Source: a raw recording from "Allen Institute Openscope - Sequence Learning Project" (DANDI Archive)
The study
Head-fixed mice on a running wheel passively watch three 2 s greyscale natural clips (A, B, C) while two-photon microscopy images four visual cortical areas at two depths each. Random-order sessions precede and follow A-B-C training, to ask whether neurons come to predict a learned sequence and whether this is common to several areas.

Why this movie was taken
One excerpt of many, not chosen for content. Awake female mouse 688426 (153 days, Cux2-CreERT2;Camk2a-tTA;Ai93) after three recorded training sessions, 16 min into a random-order session. Area PM, 163 µm deep; GCaMP6f in upper-layer excitatory neurons brightens when a cell fires. Left: fluorescence, fixed contrast. Right: dF/F against each pixel's clip median, 0% black to +45% white; flickering speckle is noise. 142 frames, about 0.42 s apart (4 raw frames averaged), 0-59.32 s; 1.2 µm pixels. Motion-corrected by the authors, smoothed; bleaching uncorrected; brief events are blurred. Onsets (s): A 2.8, 4.8, 12.8, 14.8, 20.8, 22.8, 56.9; B 6.8, 10.8, 30.8, 42.9, 46.9, 48.9; C 0.8, 8.8, 16.8, 26.8, 34.8, 36.9, 50.9, 54.9; grey -1.2, 18.8, 24.8, 28.8, 32.8, 38.9, 40.9, 44.9, 52.9, 58.9. Running (3 s means): 0-46 cm/s, near 0 at 3-6 and 36-42 s, 31-46 from 42 s.

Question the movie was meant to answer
Which cells change fluorescence, when, and is there any relation to clip, grey screen or running?

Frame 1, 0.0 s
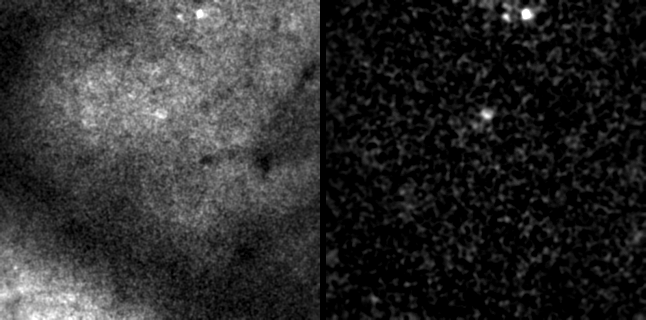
The system is a patch of layer 2/3 in PM, a higher visual area. Its excitatory neurons receive visual input from V1 and thalamus, recurrent input from their neighbours, and feedback and neuromodulatory signals that vary with arousal and locomotion. When one of these neurons spikes, calcium enters through voltage-gated channels and binds GCaMP6f, so the soma brightens quickly and dims over several hundred milliseconds; silent neurons stay close to the diffuse glow of surrounding neurites. The broad dark band and small dark spots are probably blood vessels, which contain no indicator and absorb light. The clips arrive in random order, so the experiment can ask whether cells respond to a particular clip, to grey or to running, and whether training left any trace.

The population is now sparsely active, with grey listed as on screen for 1.2 s. Only three compact sources stand out from the speckle: a strong soma-sized one with a smaller neighbour beside it at the field's edge, and a weaker one nearer the centre, each also visible in raw fluorescence. These cells have probably fired recently. In a training recording from this mouse a week earlier, weak sources at the matching edge and central positions fired about a second into clip C. A clip response is therefore possible if the listed time is off, besides spontaneous firing or a response to grey. One frame cannot separate these, nor show whether the cells fire together.

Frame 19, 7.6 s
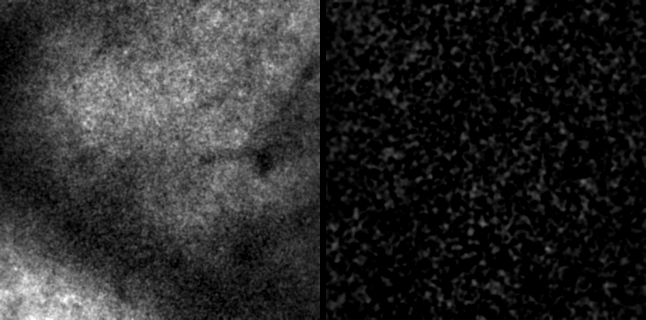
Upper-layer neurons signal in brief, sparse episodes that follow one another in a set order. After the trio of 0.0 s, a source between the centre and the vessel band appears at 0.4 s, one in the shaded tissue by the band at 0.8 s and a weak one near it at 1.3 s. A similar pass begins at 5.5 s, during the second listed A: the small edge neighbour comes first, the strong edge and central sources peak by 6.3 s, the source toward the band follows at 6.3–6.7 s, and the weak one near the shaded tissue at 7.2 s. Each strong source returns within about 2 µm of its earlier place. A repeated order points to a drive shared by these cells and is hard to produce by tissue moving through the optical section.

Other cells fire between the two passes. A ring-shaped soma just inward of the strong edge source brightens from 2.1 to 2.9 s, its ring reflecting GCaMP6f excluded from the nucleus. A soma beside a small edge vessel is strong at 4.2 s, with a source at the field's corner that saturates the display by 4.6 s. At 7.6 s nothing stands out. The two passes are listed under different stimuli, grey and A, so a visual response with a wrong label and an internally generated sequence both remain possible.

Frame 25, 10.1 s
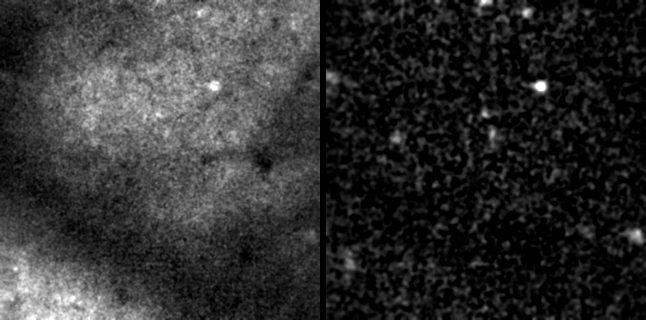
The group seen at 0.0 and 6.3 s appears to start another pass, this time under listed C and with more cells recruited. The second before it is quiet apart from one strong source at a different edge of the field at 8.4 s, gone by 8.8 s. A cell beside the larger vessel profile lights up at 9.3 s. The central source of the earlier trio returns at 9.7 s, with two weaker sources beyond the dark vessel band. By 10.1 s the strong edge source of that trio is back as well, together with a stronger soma-sized source in mid-field, another at the shaded edge and several weaker ones.

The 9.7 s source leaves a fainter residue one frame later, as expected if calcium is being cleared after a short burst. Different neurons are probably firing at different moments of one drive, and the listed stimulus has now been grey, A and C for the same cells. Spontaneous firing or arousal could still be responsible; whether these cells keep their order and their timing against the 2 s presentations would test this.

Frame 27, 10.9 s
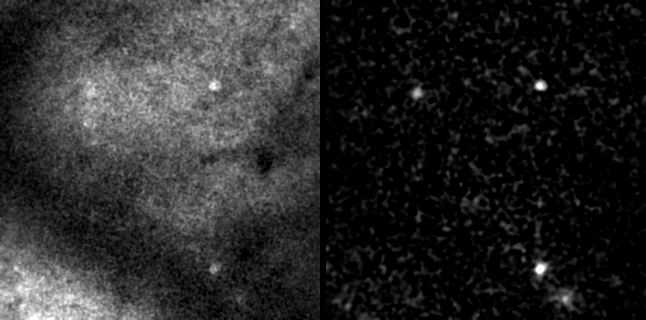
One neuron keeps signalling through the end of this presentation while activity around it turns over within a frame or two. The strong mid-field soma that appeared at 10.1 s is at least as bright at 10.5 s, then dimmer at 10.9 s. This fits repeated spiking followed by calcium clearance. A weaker neighbour nearer the centre strengthens at 10.5 s and is gone by 10.9 s, and the source between the centre and the vessel band returns at 10.5 s, the same place in the order as at 0.4 and 6.3–6.7 s.

At 10.9 s a different set appears: a strong soma in the shaded tissue, the one faintly active at 0.8 s, with a dimmer, diffuse neighbour and a weaker source on the opposite side. B is listed as beginning only about 0.1 s earlier, too little time for visual delay and indicator rise, so drive from the end of the previous clip is likelier. In the training recording of a week earlier, sources at the positions of the mid-field soma, its neighbour and the opposite-side cell fired late in C, which agrees.

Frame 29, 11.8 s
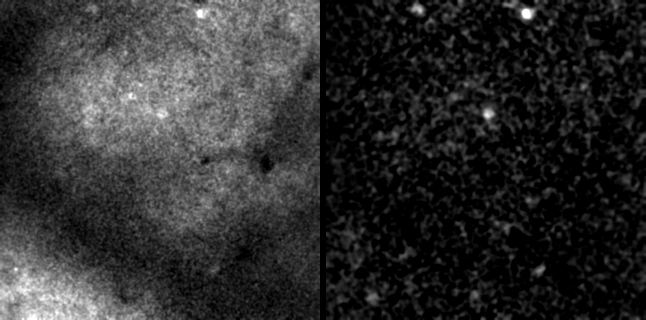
One pass of the sequence ends and the next begins. The mid-field soma is indistinguishable from background by 11.4 s. The strong soma first seen at 10.9 s dims by 11.4 s and leaves only a faint trace at 11.8 s, always in the same place, as calcium clearance after a short burst should look. The cell that lights up at 11.4 s, near the shaded tissue, is the weak source of 1.3 and 7.2 s, again the last of the series.

At 11.8 s the strong edge soma and the weaker central cell are back, within about 2 µm of where they were at 0.0 and 6.3 s. The central cell last appeared at 9.7 s, so it is firing again after about 2.1 s, roughly one presentation. B is listed as having been on for 1.0 s. A drive that restarts with each presentation would fit, whereas B-selective firing would not explain the same cells under listed C. A separate weaker edge source, already present at 11.4 s, strengthens too.

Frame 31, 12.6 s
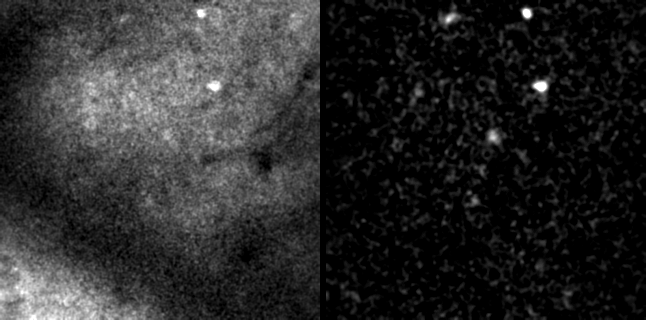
The sequence that ran from 10.1 s now repeats in the same cells, about 2.1 s later. The soma inward of the field's edge that appears at 12.2 s and is far brighter at 12.6 s is the strong mid-field soma of 10.1–10.9 s, in the same place to within about 1 µm. Its climb fits continuing spikes adding calcium faster than the cell clears it. The edge soma stays strong throughout.

The central cell leaves only a trace at 12.2 s, while the mid-field soma's neighbour strengthens by 12.6 s, as it did at 10.5 s. A source near the field's edge at 12.6 s also repeats from 10.5 s. The strong source of 8.4 s lay at a different edge and is another cell. Listed C and listed B have thus been accompanied by nearly the same firing order, at nearly the same time after onset. Either these neurons respond to something common to both presentations, or the listed clip names do not match what was on the screen.

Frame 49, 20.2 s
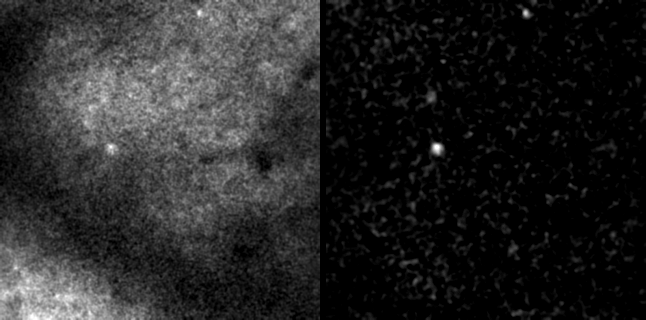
The repeated sequence runs to its end, and activity then moves to other cells before a brief quiet spell. At 13.0 s the soma in the shaded tissue saturates the display, followed by its weaker partner nearby at 13.0–13.5 s, the same closing order as at 10.9–11.4 s. Two neighbouring sources beside the vessel band are active from 13.5 s, and one lasts until about 14.7 s; almost nothing stands out at 15.1 or 16.4 s.

A strong soma at the field's edge, weakly active at 11.4–11.8 s, saturates the display at 17.2 and 17.7 s, and a source beyond the vessel band follows at 18.1 s. The two weak sources beyond the band at 17.7 s are not in the places of the 9.7 s pair. A soma bordering the vessel band is bright at 18.9 s, too soon after the listed grey onset for a grey response. It peaks at 19.4 s and stays strong at 20.2 s, which suggests continued or renewed spiking. The edge soma of 0.0 and 12.6 s also fires at 19.4–20.2 s, in the same place.

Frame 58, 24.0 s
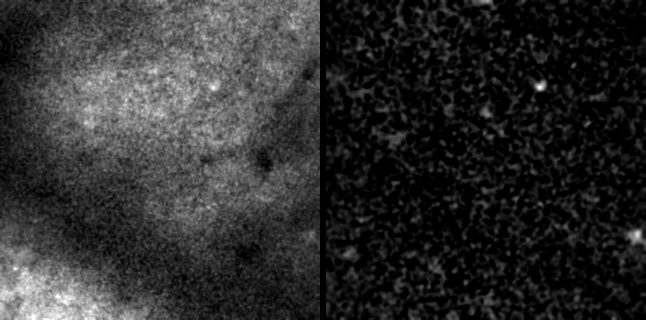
Activity passes from one long-firing cell to brief, sparse responses, and then an earlier group returns. The soma bordering the vessel band brightens again to saturation at 20.6 s, so it fires a second time, and is only a faint residue at 21.0 s, as expected from calcium clearance. A weaker neighbour stays lit until 21.9 s, so it probably keeps spiking across the listed switch to A. Two other somata, one at the far border of the vessel band, already active at 14.3 s, and one beyond it, appear at 21.5 s, then dim and are gone by 22.7 s.

At 24.0 s, 1.2 s into the second listed A, the mid-field soma of 10.1 and 12.2 s lights up together with the same source at the shaded edge that accompanied it at 10.1 s. The central cell is faintly active too. This is the opening of the sequence that ran under listed C and B, so the difference from the first listed A is unlikely to reflect adaptation to a repeated clip.

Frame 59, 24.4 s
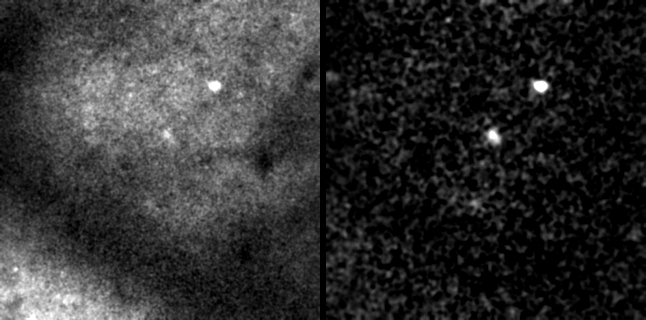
The mid-field neuron is firing a strong burst, for the third time at nearly the same moment of a presentation. Its soma is much brighter than at 24.0 s, stands out plainly in raw fluorescence and exceeds the +45% display limit, so its true peak is hidden. Continued spiking would do this by adding calcium faster than the cell can clear it. The second soma nearer the centre is the neighbour that joined it at 10.5 and 12.6 s, and the shaded-edge source drops almost to background, as it did then.

The three bursts peak 1.6–1.8 s after a listed onset, but those onsets are C, B and A. In the training recording of a week earlier, where A-B-C order is fixed, the source at this position fired late in C in each of the last five C presentations. A late-C response is therefore likelier than A drive, and the listed clip identity is in doubt.

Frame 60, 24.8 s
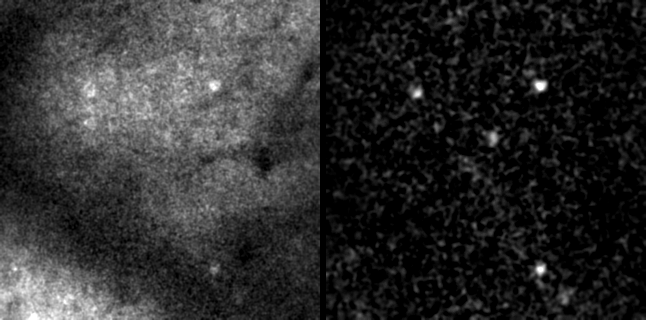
The sequence reaches its closing stage, right at the listed switch to grey. The burst soma is still the clearest cell in raw fluorescence but has dropped sharply, and its neighbour nearer the centre is now only a dim patch in the same place. Both falls fit calcium clearance after spiking slows or stops, with the burst cell lasting longer probably because it accumulated more calcium.

The two well-separated somata that appear within one frame, one across the field from the burst cell and one in the shaded tissue by the vessel band, are the pair that appeared at 10.9 s, again about 0.4 s after the burst cell's peak and again with a faint source beside the shaded one. Grey is listed as only just beginning, leaving too little time for visual delay and indicator rise. Delayed drive from the preceding clip, or activity handed on between connected neurons, would produce this fixed order; unrelated spontaneous firing would not.

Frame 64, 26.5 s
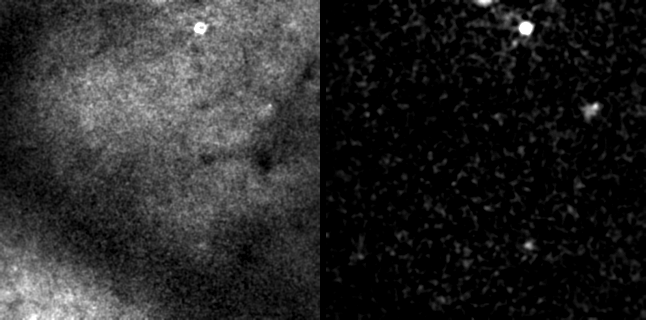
The sequence finishes and a different neuron fires an apparently strong burst about two seconds later. By 25.2 s the mid-field burst cell and its companions are close to background, consistent with calcium clearance. The soma in the shaded tissue brightens slightly and its neighbour appears, the same closing pair as at 11.4 and 13.0–13.5 s. By 25.7 s both have almost gone.

A bright punctum with a diffuse patch, probably a neurite beside a slightly out-of-focus soma, appears at 26.1 s and persists. At 26.5 s a ring-shaped soma, its dark centre the indicator-free nucleus, goes from background to beyond the display limit within one frame, with a bright edge source nearby. It is the ring-shaped soma of 2.5 s, in the same place to within about 1 µm. Both bursts come 1.7 s after a listed onset, C then and grey now. In the training recording, weak events at this position came about 1.6 s into A. C is listed as starting only at 26.8 s, so it did not start this burst, but the listing is in doubt; a late-A response is plausible.

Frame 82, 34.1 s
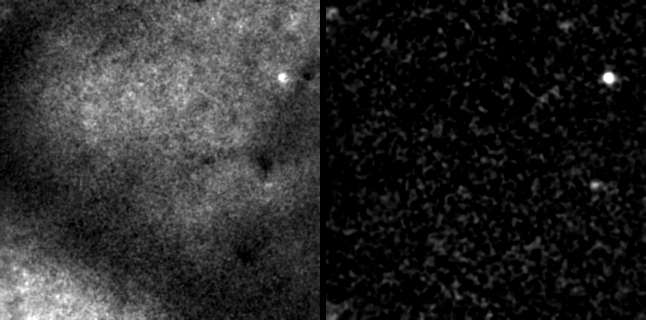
Three different groups of neurons now take turns, each in cells that have fired before. The ring-shaped soma is a dim ring by 27.8 s, as calcium clears, then brightens again at 28.6 s together with a soma in the shaded tissue, about two seconds after both were active at 26.9 s and before the listed return of grey.

The soma beside the small vessel at the field's edge is active at 30.3 s, with the corner source saturated, exactly the partners of 4.2–4.6 s. A soma near the centre follows at 31.1 s. The vessel-side soma saturates the display again at 34.1 s. It is 1.3–1.5 s into a presentation each time, listed as A, grey and grey, so it is not a grey-specific cell. At the matching position in training, a weak source fired about 1.3 s into B.

Between these, the central cell lights up at 32.0 s and the mid-field soma saturates at 32.4 s with the source toward the vessel band, a further pass of the 10.1 s sequence. An edge neighbour stays bright to 33.2 s. The groups keep their membership and their 2 s timing, while the listed stimulus varies.

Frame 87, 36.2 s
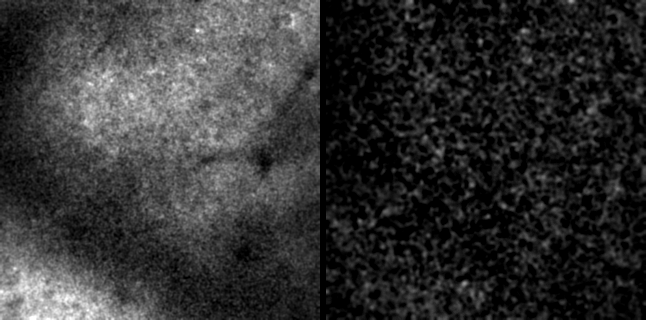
The vessel-side group completes its turn in a familiar order. The neuron beside the small vessel still saturates the display at 34.5 s, now with the corner source, and only a weak remnant is left at 34.9 s. C is listed as on for 0.1 s, too soon to have silenced it, and calcium clearance accounts for the fall.

The soma near the centre that appears at 35.3 s and is gone by 35.8 s is the one that fired at 31.1 s. In both cases it follows the vessel-side soma by about a second, so it is probably driven at the end of the same stimulus, or just after it stops, rather than by listed C. Weaker sources nearby, one of them at the mid-field burst cell's position, were already present at 34.9 s.

By 36.2 s no cell stands out, and the mid-field soma is absent at the moment when it fired at 10.1 s. That speaks against listed C as its drive, not against a reliable sequence. The diffuse neurite signal rises about 7% at 36.2 s for one frame; whether this is shared input or tissue movement cannot be told.

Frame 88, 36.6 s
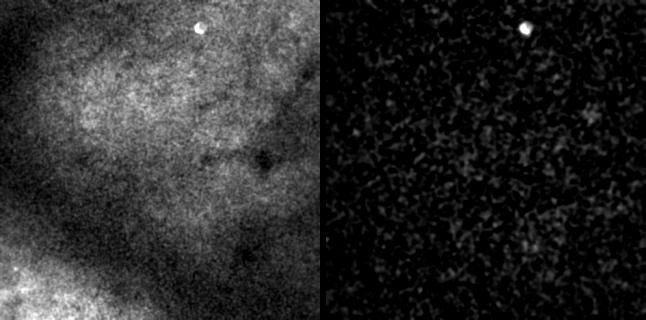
The ring-shaped neuron fires another apparently strong burst, 1.8 s into a presentation listed as C, while its sampled neighbours stay nearly silent. Its soma goes from a faint spot to beyond the display limit within one frame and is the brightest compact object in raw fluorescence in this part of the tissue. It lies in the same place, to within about 1 µm, as the soma of 2.5, 26.5 and 28.6 s, and a small dark notch in it probably marks the indicator-free nucleus. Several closely spaced spikes would load calcium this quickly.

All of these bursts fall 1.7–1.8 s after an onset, although those onsets are listed as C, grey and C. The cell is therefore timed by the presentation, which argues against spontaneous firing. The next clip has not yet started, so it cannot be the cause. The mouse is listed as coming to rest; if that reading is right, strong activity does not need sustained running. The diffuse glow falls back from its slight rise at 36.2 s.

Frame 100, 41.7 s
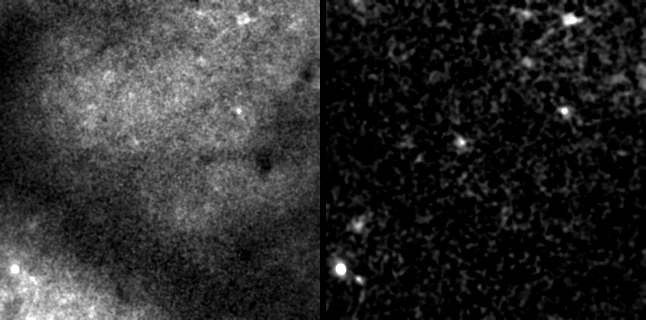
The ring-shaped neuron fires again one presentation later, more weakly, and two further groups follow it. Its soma is at background by 37.4 s and nothing stands out at 38.3 s, but at 38.7 s it brightens once more, about 2.1 s after its last burst. The weaker second response could reflect adaptation to a repeated stimulus or a change of state.

The central cell saturates the display at 40.0 s and the strong edge soma at 40.4 s, the pair of 0.0, 6.3 and 11.8 s. This time the mid-field soma that usually follows them stays dark, so the sequence runs only in part.

By 41.7 s, 0.8 s into a second listed grey, strong somata appear beyond the vessel band and at the opposite edge, with weaker ones between. This is a set not seen together before. Fast running is listed as following within about a second, so rising arousal or a movement-related signal may be recruiting these cells, but the listed times are in doubt and a delayed response to a change on the screen is equally possible.

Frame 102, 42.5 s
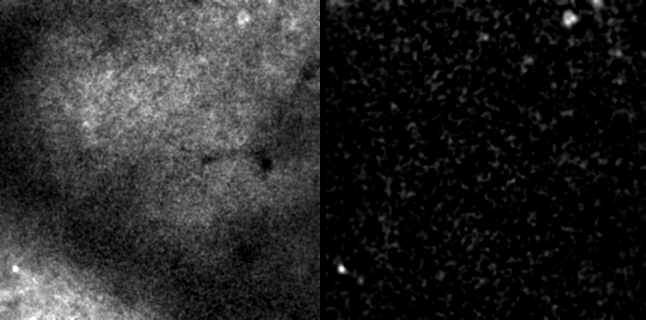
The scattered group that became active under listed grey quietens within about 0.8 s. Two weaker cells in mid-field fade first and are nearly gone by 42.1 s, while a neighbour nearer the far edge fires briefly, brightening at 42.1 s and leaving only a trace by 42.5 s. The two strongest somata last longer: the one near that edge still saturates the display at 42.1 s, then dims to a ring around its indicator-free nucleus, and the one beyond the vessel band shrinks to a small spot. Calcium clearance after bursts of different size and timing would produce this staggered decline.

The diffuse neurite glow also falls by about 5%, in keeping with a drop in shared input, though tissue movement could add to it. Fast running is listed as beginning now. If that timing is right, the drop argues against arousal as a sustained drive of these cells and leaves a transient at running onset possible. The next listed clip, B, has not yet started.

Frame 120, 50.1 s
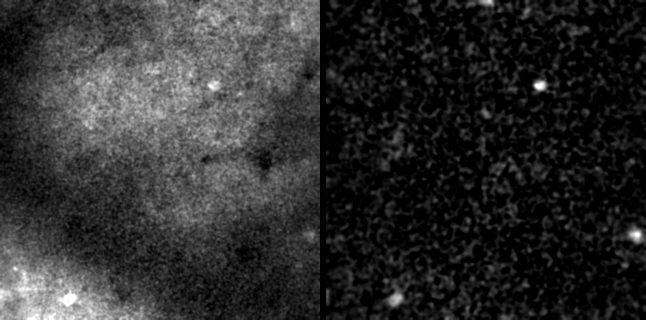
The ring-shaped neuron fires a long, strong episode that spans two presentations. Little stands out at 43.8 s, but by 44.2 s its soma saturates the display, and it stays bright until 47.1 s, dimming slightly at 45.4–45.9 s and brightening again at 46.7 s. It leaves only a trace by 47.5 s. The soma in the shaded tissue that accompanied it at 26.9 and 28.6 s fires at 44.6 s and again at 46.7 s, two seconds apart. Two drives in succession would produce this, with the ring soma's calcium not fully cleared between them. The listed stimuli, B then grey, do not match those of the earlier bursts.

The population is then quiet until 49.6 s. At 50.1 s three other well-separated somata are active. The mid-field one and the one at the shaded edge are the pair of 10.1 and 24.0 s, again 1.2–1.3 s into a presentation; the third lies beyond the vessel band. The mouse is listed as running fast throughout, and the long quiet spell argues against running as a general recruiter, if that reading is right.

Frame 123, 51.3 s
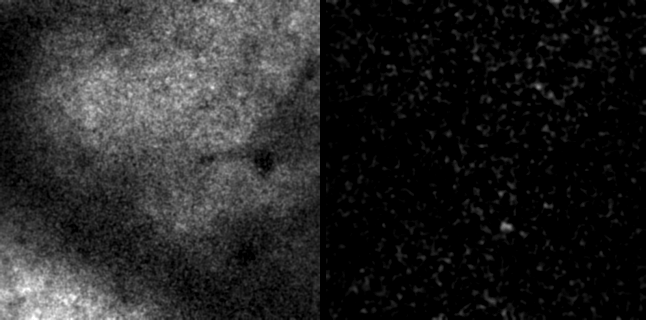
The mid-field neuron fires a sustained burst, and the cells around it follow in their usual order. Its soma is bright at 50.1 s, saturates the display at 50.5 s, 1.6 s into listed B, and is still strong at 50.9 s, as continued spiking would produce. Its neighbour nearer the centre and the source toward the vessel band are weakly active at 50.5 s. The somata at the shaded edge and beyond the vessel band have almost gone by then, which fits clearance after fewer spikes.

The two cells of 50.9 s, one across mid-field and one in the shaded tissue, are the pair of 10.9 and 24.8 s. C is listed as only just starting, so it cannot have driven them. By 51.3 s the burst cell is a trace, the pair is gone and the weak source that remains is the closing cell of 11.4 and 25.2 s. The same order has now run under listed C, B and A, so this is not B drive; it is one recurring response whose stimulus the listing does not identify.

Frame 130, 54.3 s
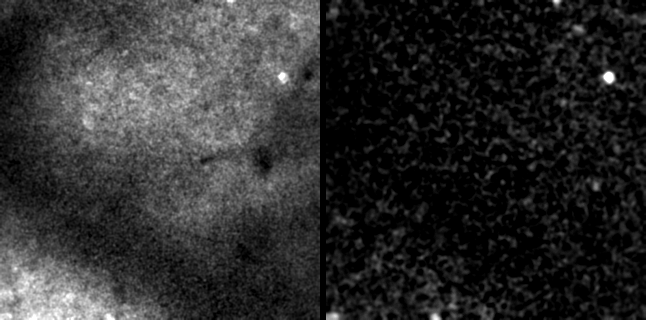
Activity passes from single neurons to a changing group and then to the vessel-side neuron. A soma bordering the vessel band, the one of 14.3 and 21.5 s, exceeds the display limit at 52.2 s and is gone by 53.0 s.

At 53.0 s sources appear at opposite edges. One is an elongated process, probably a dendrite, already bright with a soma at its inner end; by 53.4 s a second soma at the edge has joined them. The process is gone by 53.9 s, while the two somata fade more slowly. A thin dendrite can clear calcium faster than a soma, though the process led the edge soma and may belong to another cell. At the edge soma's position, a source fired about a second into B in most training presentations.

The cell beside a small edge vessel goes from weak at 53.9 s to saturated at 54.3 s, with the corner source active as well. It is the neuron of 4.2, 30.3 and 34.1 s, in the same place to within about 2 µm and again 1.3–1.5 s into a presentation. One of its four bursts fell under listed A, so it is not grey-specific, and its partners point to one recurring stimulus response.

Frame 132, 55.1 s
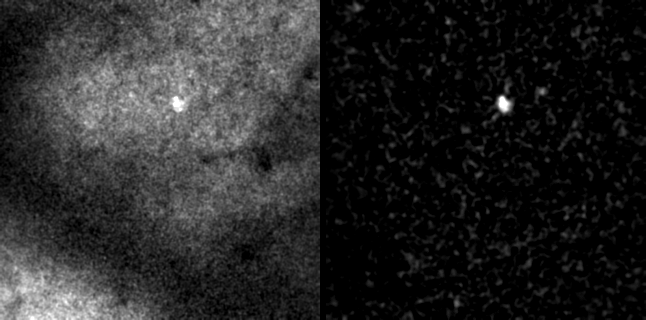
The vessel-side group completes its order for the third time. The cell beside the small edge vessel is already much dimmer at 54.7 s, while grey is still listed, and undetectable by 55.1 s, as a brief burst followed by calcium clearance would produce. The somata at the far edge also fade to a trace or nothing.

A mid-field soma rises from background to beyond the display limit within one frame at 55.1 s and stands out in raw fluorescence, with a weak neighbour at the place of the mid-field burst cell. It is the soma of 31.1 and 35.3 s, to within about 2 µm, and each time it follows the vessel-side cell by about a second. The weak source near the centre at 51.3 s was a different cell. C is listed as beginning only about 0.2 s earlier, and the earlier two bursts fell 0.3–0.5 s into listed B and C, so an onset response to one clip does not account for all three. Firing at the end of the stimulus that drives the vessel-side cell, or at its offset, fits better.

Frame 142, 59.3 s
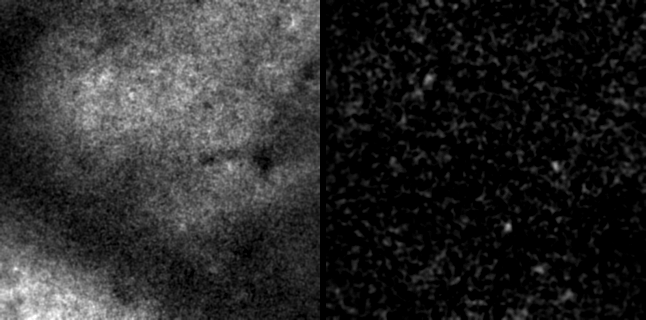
Activity stays sparse, then the mid-field sequence runs a sixth time. The burst cell of 55.1 s is at background by 56.0 s. A weak source elsewhere at 56.0 s, the one lit at 21.9 s, fades by 56.4 s, and only faint, scattered sources follow. The mid-field soma is bright at 58.1 s and saturates the display at 58.5 s, 1.6 s into listed A, with its neighbours weakly active. The pair across mid-field and in the shaded tissue appears at 58.9 s, and the closing cell at 59.3 s.

The six bursts all peak 1.6–1.8 s into a presentation, but under listed C, B, A, B, B and A. The names fit if each clip was on the screen about 22 s, or 11 presentations, later than listed. From 20.8 s, the mid-field sequence then falls in C, the ring soma in every A and the vessel-side soma in every B, the same clips at which sources in these positions fired in training. The neurons are probably reliable, clip-selective visual responders, and the mismatch lies in the listed times. The running values may be displaced too, so no link to running can be drawn.

